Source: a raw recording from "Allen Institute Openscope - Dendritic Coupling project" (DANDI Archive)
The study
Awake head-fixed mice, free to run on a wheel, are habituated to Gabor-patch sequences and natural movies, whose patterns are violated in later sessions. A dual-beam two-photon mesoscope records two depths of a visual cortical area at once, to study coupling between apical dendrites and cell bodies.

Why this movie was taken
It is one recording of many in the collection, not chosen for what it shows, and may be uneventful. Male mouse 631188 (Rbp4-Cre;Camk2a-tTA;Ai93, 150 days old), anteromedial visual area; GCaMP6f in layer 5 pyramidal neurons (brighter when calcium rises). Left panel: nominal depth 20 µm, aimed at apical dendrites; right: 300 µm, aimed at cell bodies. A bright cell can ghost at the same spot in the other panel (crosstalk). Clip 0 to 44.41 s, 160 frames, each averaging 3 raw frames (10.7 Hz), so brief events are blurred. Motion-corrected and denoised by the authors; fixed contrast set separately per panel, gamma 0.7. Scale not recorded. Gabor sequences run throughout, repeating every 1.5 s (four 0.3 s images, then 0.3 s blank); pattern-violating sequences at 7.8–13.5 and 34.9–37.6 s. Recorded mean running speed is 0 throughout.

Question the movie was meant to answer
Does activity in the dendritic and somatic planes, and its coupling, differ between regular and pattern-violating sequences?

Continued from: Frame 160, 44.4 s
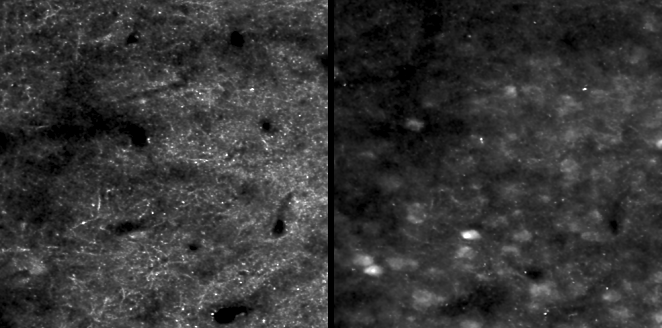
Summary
Layer 5 pyramidal neurons receive input on dendrites near their deep cell bodies and on apical tufts in layer 1. In other work, back-propagating spikes and dendritic calcium spikes connect these compartments. Here GCaMP6f showed mostly sparse, staggered somatic bursts, which usually faded within about a second. Several cells rose together near 8.4–8.9, 10.9, 20.4 and 34.9 s. A soma just below the brightest cell peaked at 20.4 s, and the two cells of the bright pair fired in succession from about 34.4 to 35.2 s.

The superficial dendrites showed briefer, often multi-branch calcium events, the clearest at 7.3, 12.8, 14.2–14.5, 15.9, 17.0, 20.4 and 31.8 s, plus a confined one at 36.6 s. Their near-synchronous onset suggests dendritic spikes or invading somatic bursts. A beaded row of puncta active from 25.1 to about 27.7 s looked more like local spine or bouton activity. Some dendritic and somatic events overlapped, but no branch could be traced to its soma. The mouse was recorded as stationary, so running does not explain these events.

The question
The movie answers only partly: it shows what activity occurs, but does not settle whether violations change it. Both planes were active in both conditions. The dendritic plane's active area was the same in violation blocks and regular sequences (about 0.1% of the field). The deep plane's was higher in violation blocks (about 0.46 against 0.26%), but there are only two blocks, and much of that activity (8.4, 34.9 s) came before the fourth image, the unexpected one in related work (PMC10860604). Another recording of this mouse showed the opposite, and one of a second mouse no difference. The most consistent soma–dendrite pairing is a lower-left soma that rose strongly with its branches at 7.3 s and weakly with them at 9.5 s, once outside and once inside a violation block. Other overlaps (14.5, 20.4, 31.8 s) lay outside the blocks. Coupling stays unproven because crosstalk and untraced branches limit pairing.

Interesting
1. Most dendritic events began within about 0.3 s of a sequence start (0.6, 12.6, 14.0, 15.6, 17.0, 20.1, 36.6 s), suggesting tuft drive tied to the first image. The 31.8 s event began in the preceding blank, and 7.0 s does not fit. Confidence is low: frames last 0.28 s, and three other recordings, two of this mouse, showed no such clustering. Test event phase across the session against shuffled times, and vary blank length.

2. Somatic calcium did not predict tuft calcium. The soma below the brightest cell fired at 8.9 s with its 20.4 s branches dark, which fits weak bursts failing to reach the tuft, as for about 40% of somatic events in V1 (PMC6974354). The rounded left-side soma, however, rose more at 39.9 s than at 31.8 s, yet the 31.8 s branches barely responded. Either it is not their parent, or the 31.8 s event was driven by tuft input. Confidence is good for the observations, low for the cause. Trace single cells through depth, and compare burst size with tuft calcium.

3. Two groups of branches were active from 14.0 s: one peaked at 14.2 s, the other at 14.5 s, and some of the first group had fired without the second at 12.8 s. This probably means separate tufts, since sibling branches in V1 are highly correlated (PMC6974354), but branch-specific calcium entry is possible. Confidence is good that the time courses differ. Test with sparse labelling and faster volumetric imaging, then local NMDA-receptor or calcium-channel block.

